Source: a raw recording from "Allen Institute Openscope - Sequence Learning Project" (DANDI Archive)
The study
Head-fixed mice on a running wheel passively watch three 2 s greyscale natural movie clips (A, B, C) while four visual cortical areas are imaged at two depths each. Random-order sessions come before and after training on the fixed sequence A-B-C, to ask whether cortical neurons come to predict a learned sequence.

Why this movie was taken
It is one of many recordings, from a random-order session with no earlier training on record; the excerpt was not chosen for its content. Awake female mouse 688426 (141 days; Cux2-CreERT2;Camk2a-tTA;Ai93), lateromedial visual cortex (LM), 165 µm deep, two-photon. GCaMP6f in upper-layer excitatory neurons brightens when a cell fires. Left: fluorescence. Right: same field, dF/F against each pixel's median in this clip, black 0% to white +49%; flickering speckle is noise. 142 frames over 59.32 s (about 0.42 s apart), each averaging 4 raw frames, smoothed; 1.21 µm per pixel. Stimuli change every 2 s from 0.8 s; grey screen at 8.8-10.8, 14.8-18.8, 36.8-38.8, 40.8-44.8, 48.8-52.9 and from 58.9 s, clips otherwise. Running mainly about 6-21, 36-45 and 51-57 s. Brief events may be blurred; constant brightness is absent from the right panel.

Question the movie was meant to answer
Which cells or processes change in fluorescence, when, and does this relate to clips, grey screen or running?

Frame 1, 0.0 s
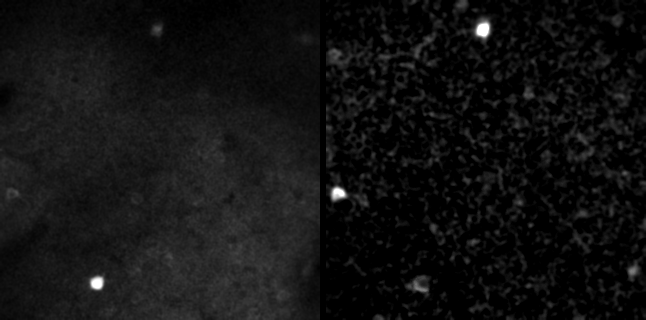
These are excitatory layer 2/3 neurons in LM, a higher visual area that receives strong input from primary visual cortex. When such a cell fires, calcium enters through voltage-gated channels and binds GCaMP6f, which brightens within tens to hundreds of milliseconds and fades as calcium is pumped out, so fluorescence is a slow, indirect trace of spiking. Upper-layer neurons typically fire sparsely. The recording asks which cells follow the clips, the grey screen or running, in a mouse with no recorded sequence training that could have built up predictions.

At this moment a clip is on and the mouse is outside its main running bouts. Most of the population is quiet: neuropil, the mesh of dendrites and axons, gives a dim haze with few distinct somata. Two cells, one near the top of the field and one at the left edge, are well above their own medians, so they are probably firing or still clearing calcium from earlier spikes. The left-edge cell appears as a ring, as expected when GCaMP is kept out of the nucleus. The brightest soma, lower left, is only weakly raised, by about 8% across its whole width, which could be the tail of earlier firing. Its filled brightness probably reflects heavy indicator expression, including in the nucleus, or chronically high calcium rather than a burst now. One frame cannot link any of this to the clip.

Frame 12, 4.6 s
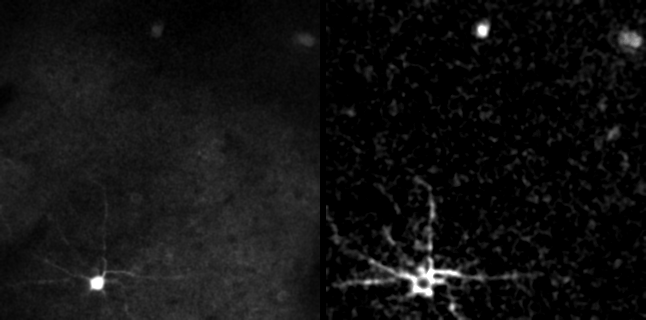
The brightest neuron, lower left, has now fired strongly, probably in a burst. Its processes were not distinct at 3.8 s, appear at 4.2 s, and by 4.6 s dendrites light up for over 100 µm around the soma. Such a near-simultaneous rise suggests back-propagating action potentials opening dendritic calcium channels, though synaptic input or local spikes could add to it. In dF/F the soma's rim rises while its centre barely changes, probably because the centre is already so bright that its signal is close to saturation. A fainter rise at 2.9 s with a short process attached is probably a smaller calcium event in the same cell.

Other cells fire separately: the left-edge neuron had cleared its calcium by 0.8 s, while a central neuron switched on within about 0.5 s of the 0.8 s clip change, peaked near 1.3 s and was largely dark by 2.1 s. The top cell stays raised in repeated steps, which for GCaMP6f implies repeated firing. A blurred upper-right structure also jumps at 4.2 s, as an out-of-focus cell or dendrite firing would. The bright neuron's burst comes late in a clip, before the main running bout; one occurrence establishes no tuning.

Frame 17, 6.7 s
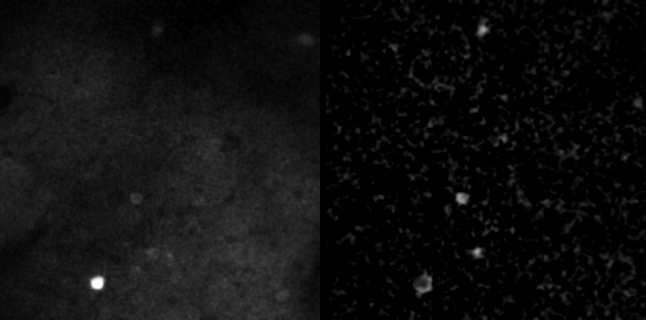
The burst has ended, and the bright neuron is clearing its calcium from the outside in. Its long dendrites are already fading at 5.0 s and only stubs remain at 5.5 s, while the soma's rim stays raised and is weak by 6.7 s. Thin dendrites have more membrane per volume, so pumps probably empty them faster; a saturated soma and a few late somatic spikes could add to the difference. No second dendritic flash appears, which fits one short burst.

Other neurons take brief, separate turns. A right-hand cell, faint at 4.6 s, peaks at 5.0 s and is gone by 5.9 s; its onset straddles the 4.8 s clip change, so a response to the new clip is unproven. A small cell up and to the side of the bright neuron rises at 6.3 s. At 6.7 s the central neuron that fired near 1.3 s brightens again, now late in a different clip and around running onset, so one clip alone does not account for its firing. The neuropil does not brighten overall, giving no sign yet of a population-wide running effect. The top cell declines slowly.

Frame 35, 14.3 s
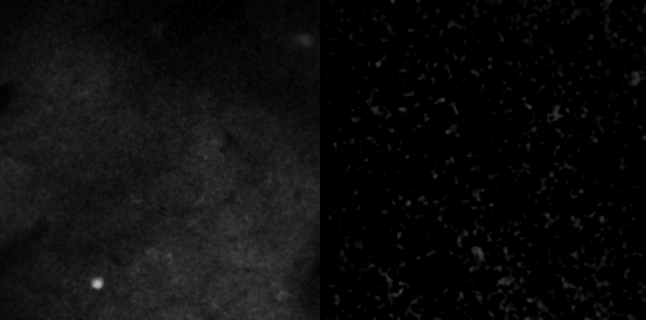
Different neurons keep taking brief turns while the bright lower-left neuron falls silent. As the mouse runs, its soma dims steadily, losing over 40% of its central brightness between 6.7 and 14.3 s without a single dendritic flash, although clips are showing for most of that time. The field stays in register and other cells keep their outlines, so slow calcium clearance in a neuron that has stopped bursting fits better than movement.

One neuron is strongly active without a clip on screen. An upper-left cell rises by 9.3 s with a patch of surrounding neuropil, peaks near 10.1 s and is quiet by 11.8 s, so most of its activity falls within the grey period. Clip offset, spontaneous drive or running could explain it. A cell below it is already faintly raised at 8.0 s, before grey onset. Two neighbouring central cells flash separately, at 9.3 and 13.0 s; the later flash is close to the 12.8 s clip change, but once is not tuning.

The blurred upper-right structure jumps at 7.6 s and again from 10.1 s, each time fading over 1-3 s. That fast rise and slow fall is the shape of a calcium transient, so it is probably an active cell or dendrite out of focus. The neuropil shows no sustained running-related rise.

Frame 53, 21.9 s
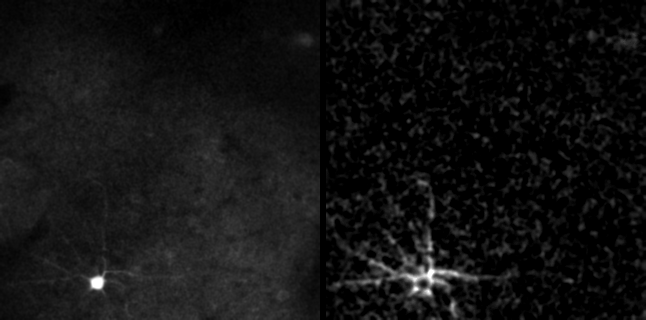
The bright lower-left neuron has fired a second strong burst as running ends. After staying dark through the running bout, its soma begins to brighten between 18.5 and 19.8 s with only a faint dendritic signal, probably from weaker firing. At 20.6 s its dendrites are still undetectable; they light by 21.5 s, and at 21.9 s most of the tree and the somatic rim remain raised together, again fitting back-propagating spikes. The burst begins soon after the 20.8 s clip change, whereas the first came late in a clip, so clip tuning remains unproven. Both bursts came outside running, and the silence between them nearly matches the bout, so running or the arousal that goes with it may suppress this cell; one bout cannot show that.

Other neurons do the opposite and fire during running. In the preceding grey period a left-hand cell stays raised from 16.8 to 18.1 s, an upper-left cell is raised at 16.8 s, and a central-right cell and a lower-central cell flash at 17.7 s. During the next clip an upper-central cell flares at 20.2 s. The mouse was running through the grey, so clip offset, spontaneous drive and running cannot be separated. The upper-right structure again jumps and fades, as a calcium signal would.

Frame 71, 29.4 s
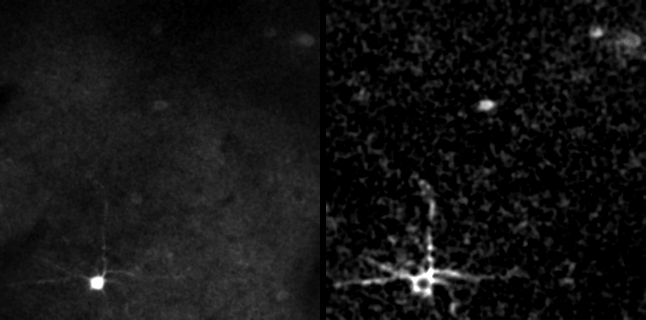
The bright lower-left neuron has fired two more strong bursts in quick succession while the mouse is at rest. Its dendrites are dark again by 23.1 s, but its soma is not empty: the rim still holds more than half of its rise above the low it reached during running, and it dims only gradually through 26.5 s. At 26.9 s soma and dendrites brighten together, and by 27.3 s the whole tree out to the hooked tip is lit, as strongly as in any burst so far. By 28.2 s the rim and dendritic stubs are bright but the long branches are dark, so the branches emptied first. At 29.4 s the whole tree is raised again, marking the second burst.

The neuropil near the bright neuron lifts by a few percent at 27.3 s, more than elsewhere; shared local input or its own out-of-focus dendrites could explain this. An upper-central neuron switches on by 29.0 s, just after the 28.8 s clip change, and an upper-right cell, already raised at 28.2 s, peaks in the same sample. Both bright-neuron bursts start within about 0.6 s of a clip change, but the first burst, at 4.2 s, did not, so a fixed clip phase is not established. Running is not needed for any of this. The blurred upper-right structure jumps at 29.4 s, with the mouse at rest and the field in register, which favours calcium over a focus shift.

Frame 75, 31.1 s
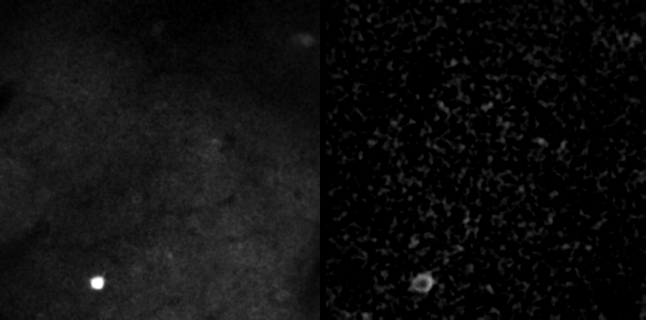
The bright lower-left neuron is clearing its latest burst, again from the outside in, with no new dendritic flash. By 29.9 s its long branches are faint and broken while the proximal stubs stay bright. By 30.3 s the branches are lost in noise, and the somatic rim then dims steadily through 31.1 s. This repeats the pattern after the first burst and fits faster calcium removal from thin dendrites. The thick proximal dendrites, well above noise, also fall faster than the soma, so weak signal alone does not explain the order.

The upper-central neuron dims at 29.9 s, partly recovers at 30.3 s and is near baseline by 31.1 s, so it probably fired at least twice. Its activity falls within the clip begun at 28.8 s, but one presentation cannot establish tuning. The small upper-right cell is quiet by 29.9 s. The blurred structure beside it fades over about 1.5 s after its abrupt rise, outside the main running bouts, which favours calcium clearance over focus drift. A central-right cell is weakly raised at 30.7 and 31.1 s, too close to the 30.8 s clip change to assign to either clip.

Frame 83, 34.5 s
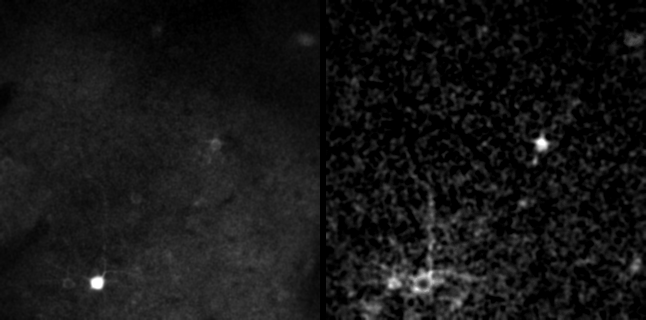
The bright lower-left neuron has begun another strong burst after its soma faded to about its clip median by 33.2 s, still well above the low it reached during running. By 34.1 s its somatic rim and proximal dendrite are raised while the long hooked branch is barely visible; by 34.5 s that branch and the side dendrites are lit. Probably further spikes recruited calcium entry farther out, as back-propagation itself is far too fast to resolve here.

A ring-shaped neighbour and the surrounding neuropil rise too at 34.5 s, the neuropil by 4-5% near the bright cell and less elsewhere, suggesting shared local input, although the bright cell's out-of-focus dendrites could add to the haze. The central-right neuron, which also fired at 17.7 s, flares with a nearby spot, possibly its process, within one sampling interval. This shared activity falls late in a clip, before the next main running bout, but one coincidence shows no tuning.

Earlier, two central cells rise briefly at 31.6 s, and the upper-right structure peaks near 32.8 s without running, further weakening running-related focus shifts as its cause.

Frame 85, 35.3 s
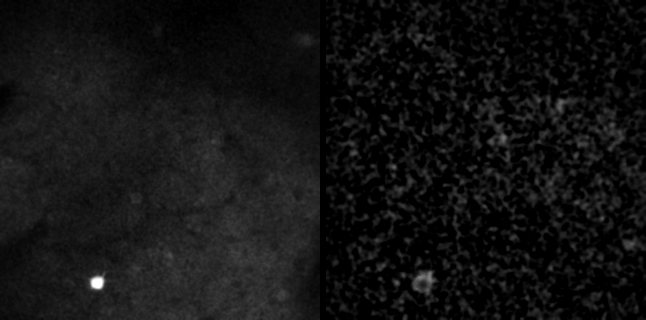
The coordinated activity has ended quickly, and the bright lower-left neuron is clearing its burst from the outside in. Its long hooked branch is lost in noise by 34.9 s, while the rim and a proximal stub remain raised and dim further by 35.3 s. As with earlier bursts, there is no second dendritic flash, so strong firing probably stopped around 34.5 s.

Its ring-shaped neighbour and the surrounding neuropil fall steeply within one sampling interval. That fits a short volley of shared input; the field stays in register, so sideways movement does not account for it. The central-right neuron drops steeply by 34.9 s and is quiet by 35.3 s, consistent with a brief burst and GCaMP6f's fast decay.

The central neuron that fired near 1.3 and 7.2 s is raised again at 34.9 s and nearly quiet by 35.3 s, and a cell beside the central-right neuron is weakly raised in both later samples. Both appear around the 34.8 s clip change, too close to separate a response to the new clip from spontaneous firing.

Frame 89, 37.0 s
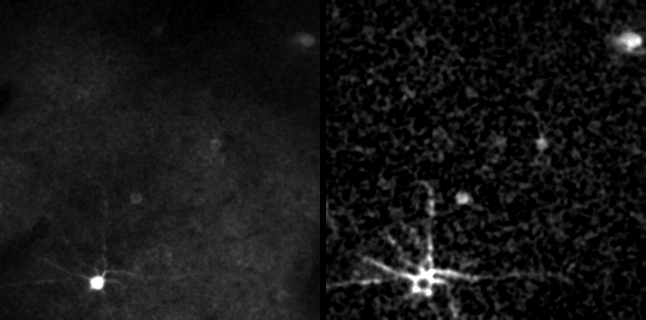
The bright lower-left neuron has fired again in at least two volleys, the second stronger. It is still clearing its last burst at 35.8 s. By 36.2 s its rim, side dendrites and parts of the hooked branch are raised together, and at 36.6 s the outer branches fade while the rim holds. By 37.0 s the whole tree is brighter than before, out to the branch's hooked tip. Renewed spiking on top of leftover calcium probably explains this, with back-propagation filling the branches.

The first volley precedes the 36.8 s grey onset, so clip offset cannot have started it, though it could have helped the second. Running begins around 36 s and might contribute, but earlier bursts came without it.

The central neuron raised at 34.9 s climbs again from 36.2 s and is clear by 37.0 s, now in grey, after firing in clips before; the central-right neuron also rises again. The upper-right structure jumps at 36.6 and 37.0 s while the field stays in register, which fits calcium in an out-of-focus cell better than a running-related focus shift. The neuropil lifts by only about 1-3% across the field, so these cells are active without a strong general rise.

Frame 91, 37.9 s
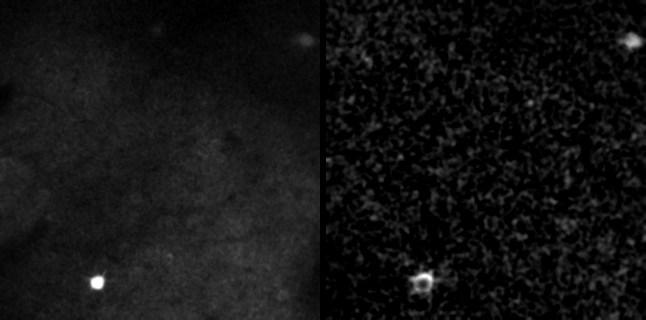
The bright lower-left neuron has stopped its strong firing and is clearing calcium, while most other active cells fall quiet, all within the grey period. Although its tree was brighter at 37.0 s than in the preceding volley, by 37.4 s the long branches are nearly lost and only short stubs remain. By 37.9 s little but the dimming somatic rim is left. No further dendritic flash appears, so neither the grey screen nor ongoing running is sustaining the burst.

The central neuron drops from clearly raised to baseline by 37.4 s, while the central-right cell is faint then and gone by 37.9 s. The field shows no displacement at this moment, so brief firing followed by GCaMP6f's fast decay is the simplest reading. The upper-right structure fades more gradually and is still raised at 37.9 s, consistent with slower calcium clearance or continued firing.

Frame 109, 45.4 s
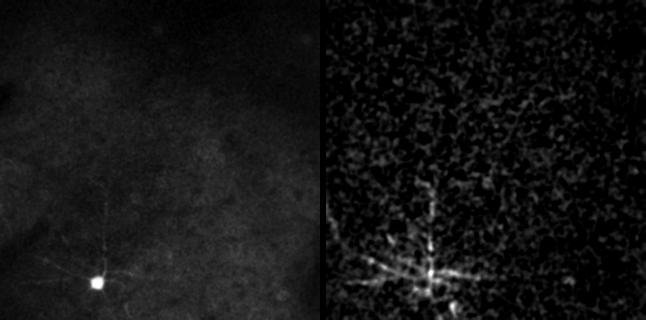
The bright lower-left neuron has fired a new burst as running ends, after about 7 s of dark dendrites that span the fastest running of the movie. Its tree is dark from 38.7 to 45.0 s, through both a clip and 4 s of grey, and is fully lit at 45.4 s, about 0.6 s after the next clip began. Clip onset could drive it, but no burst was evident after grey ended at 10.8 or 38.8 s. As in the first bout, silence during running and return at its end suggest that running or arousal suppresses this cell.

The soma had sunk below its own clip median by 40.4 s, visibly dimming in raw fluorescence, then brightened sharply with the burst, so dF/F understates this somatic rise.

Other neurons are more active meanwhile. Several become active at 40.4 s, before grey onset, with a haze confined to the lower part of the field that returns at 41.2 s, suggesting short shared volleys. A right-of-centre upper cell is already weakly raised by 40.0 s, becomes very bright at 41.7 s and fades by 42.9 s, so grey onset did not initiate its activity. An upper-left cell with a thin process is active during grey. The upper-right structure has fallen below its median by about 40 s and keeps dimming, probably as leftover calcium clears.

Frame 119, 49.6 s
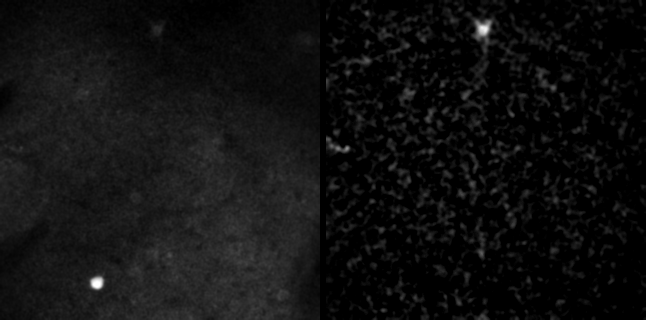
The bright lower-left neuron fired two bursts close together at rest, then fell silent, and activity passed to other cells in grey. By 46.3 s tree and somatic rim are back near their clip medians, yet by 46.7 s the tree is fully lit again out to its hooked tip. The first clearance is unusually quick, probably because that burst was smaller and began from a low somatic baseline. After the second, the rim outlasts the branches, fading through 48.4 s. The second burst comes too near the 46.8 s clip change for the new clip to be a likely cause. A spot below the soma flashes with both bursts, so it is probably one of its own dendrites.

By 49.6 s the neuron near the top, strongly active as the movie began and largely quiet since about 9 s, is firing again, with calcium also raised in its processes. It was quiet at 48.8 s, so it rose during grey, before running: clip offset or spontaneous input could drive it, but not that running bout.

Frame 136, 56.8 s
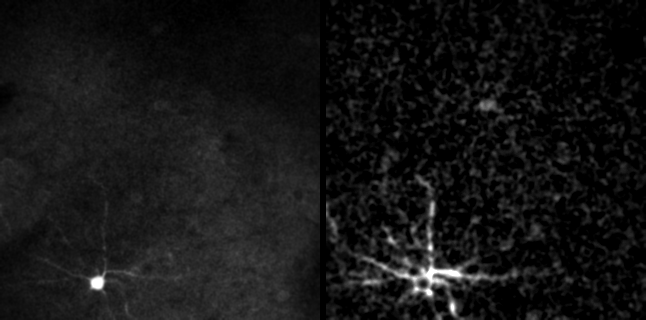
The bright lower-left neuron has fired again after clearing its calcium and staying silent at every sampled moment from 49.6 to 55.5 s. Its soma dims visibly in raw fluorescence until 55.5 s; soma and dendrites then climb together over three samples from 56.0 s, and by 56.8 s the rim and whole tree, out to the hooked tip, are raised, again fitting back-propagating spikes. The rise starts about 1.1 s into a clip. The neuron was silent through most of the running bout, as in the two earlier ones, though its silence began before running, and it fires again as the bout nears its end; it showed no burst just after grey ended, so clip onset does not reliably drive it.

Other cells are busier. An upper-left neuron flashes at 50.1-50.5 s. Around running onset, still in grey, at least four other cells are raised at 50.9 s, a lower-central one becomes very bright at 51.3 s, and neuropil across the field lifts by 2-5%. The field stays in register, so running-related arousal is a fair candidate; by 52.2 s these cells are quiet despite continued running. The lower-right one is raised again at 53.0 s, too close to clip onset to be assigned to it. The top neuron fades to baseline by 54.3 s, and the central-right neuron, seen several times before, is briefly active at 55.5 s.

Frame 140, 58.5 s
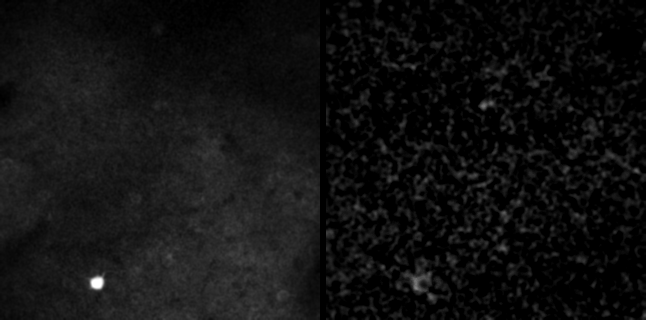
The bright lower-left neuron has stopped firing strongly and is again clearing its burst from the outside in. Its long branches are already faint by 57.2 s and only short stubs remain by 57.6 s. The somatic rim outlasts them, dimming to a weak trace by 58.5 s. No second dendritic flash follows, so neither the new clip nor the end of running, both near 57 s, immediately sets off another strong burst. Most of the bursts noted so far began during clips, but clips fill most of the recording and the bursts keep no fixed phase, so this suggests no clear visual drive.

The upper-central neuron that fired at 29.0 and 30.3 s is weakly raised from 56.4 s, flares at 58.1 s and is faint again by 58.5 s, consistent with a few spikes and GCaMP6f's fast decay. Its strong flares in both episodes fell within presentations of clip B, which hints at a preference. But their delays after clip onset differ, it did not respond clearly to every B, and its weak rise here began before this clip, so tuning is unproven. This peak comes after the main running bout and before the grey screen, so neither running nor clip offset is required.

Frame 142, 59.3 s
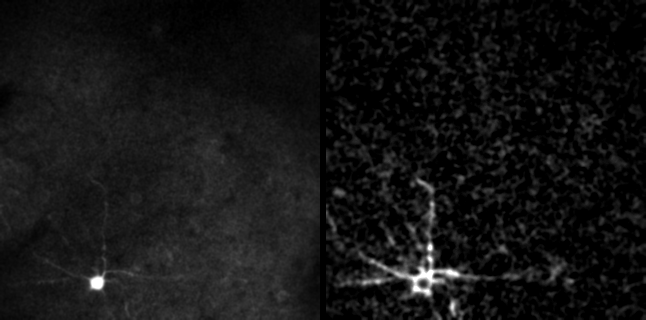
The bright lower-left neuron has fired another strong burst just after the grey screen appeared at 58.9 s, with the mouse at rest. Only a weak rim signal remains at 58.9 s, with no long branches, so this is not leftover calcium. By 59.3 s the rim and the tree are lit out to the hooked tip, with the spot below the soma raised too, again fitting back-propagating spikes. Clip offset could have triggered it, as it might have helped the volley near 37 s, but no burst was evident after grey began at 8.8, 14.8, 40.8 or 48.8 s. A burst without a clip and without running leaves spontaneous or internally timed drive, released at rest, as a plausible cause, though one case does not prove it.

At 58.9 s, before that burst, the left-edge neuron that was bright as the movie began flares strongly, while upper-central, right-hand and right-edge cells rise weakly; nearly all are quiet by 59.3 s. With the field in register, a brief shared volley with rapid GCaMP6f decay is the likelier reading. The clip ends showing sparse, mostly separate activity without established clip selectivity.

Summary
Excitatory layer 2/3 neurons in LM fire sparsely, and GCaMP6f reports the calcium that spikes admit. Over 59 s most of the population stayed dim, while single neurons took brief, separate turns. Some came back: the central neuron (1.3, 7.2, 34.9, 37.0 s), the central-right one (17.7, 34.5, 37.0, 55.5 s) and the upper-central one (29.0, 30.3, 58.1 s). One very bright neuron dominated. Its dendrites lit with the soma in about eleven bursts, near 4.6, 21.5, 27.3, 29.4, 34.5, 36.2, 37.0, 45.4, 46.7, 56.8 and 59.3 s, fitting spikes that back-propagate into the tree. The strongest include 27.3 s. After bursts its branches dimmed within about a second, while the soma faded over several seconds and often had not emptied before the next burst. Its long silences (about 6-20, 38-45 and 49-55.5 s) fell largely in the three running bouts. Its long hooked branch lies within the imaging plane, so it is more likely a basal or oblique dendrite than one heading for the pia. Shared rises were few and short (34.5, 40.4, 50.9, 58.9 s).

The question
Partly answered. Which cells change and when is clear. For running, the bright neuron shows an inverse relation: eight bursts began in about 29 s of rest and three in 30 s of running, those three near the start or end of a bout, and its soma dimmed through each bout without any shift of the field. In a recording of the same field four days later the same neuron again burst mostly at rest and dimmed during fast running. The other cells tended the opposite way, with about twice as many raised at any moment during running. In other work every mouse visual area, LM included, holds neurons tuned positively and negatively to running (PMC8967903). Three bouts, mostly overlapping the grey periods, show association, not cause.
For clips, the bright neuron's bursts began in A (four), B (one), C (four) and grey (two), roughly in proportion to clip and grey time, with no fixed phase. The upper-central neuron's strong flares all fell in clip B, but not in every B. Other cells rose during grey, so an ongoing clip is not required. Repeats are too few to claim tuning or its absence, and nothing here tests prediction.

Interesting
1. The bright neuron's soma is filled. Its centre looks flat in dF/F during bursts only because it is near saturation: in raw fluorescence it falls to about half or less in long silences and recovers with bursting, so the nucleus probably holds indicator. Neurons recorded in related GCaMP6 mice, this line included, had nuclei free of fluorescence (PMC8060029), so this cell is atypical and its bursting may reflect altered physiology. It still burst four days later, which argues against a dying cell. Epileptiform events reported in such mice, rarely in this genotype, spread over large areas (PMC5604087), unlike these single-cell bursts. I am fairly sure of the filling and unsure of the rest. Test nuclear exclusion and health histologically.

2. Its dendrites dim before its soma. After 27.3 s the thick proximal dendrite, well above noise, lost nearly all its rise within 0.9 s, while the somatic rim kept about 70%. Faster extrusion from branches with high surface-to-volume ratio is likely; saturation or heavy calcium buffering by indicator in the soma could contribute. I am confident of the order and moderately sure of the cause. Fit decays at the full frame rate after known spike trains from a patched cell.

3. The blurred upper-right structure jumps within one sample and fades over 1-3 s, both at rest (4.2, 29.4 s) and while running (7.6, 36.6 s), with the field in register. It is probably an out-of-focus active cell or dendrite rather than focus drift. I am fairly sure it is a calcium signal. Take a z-stack to identify it.

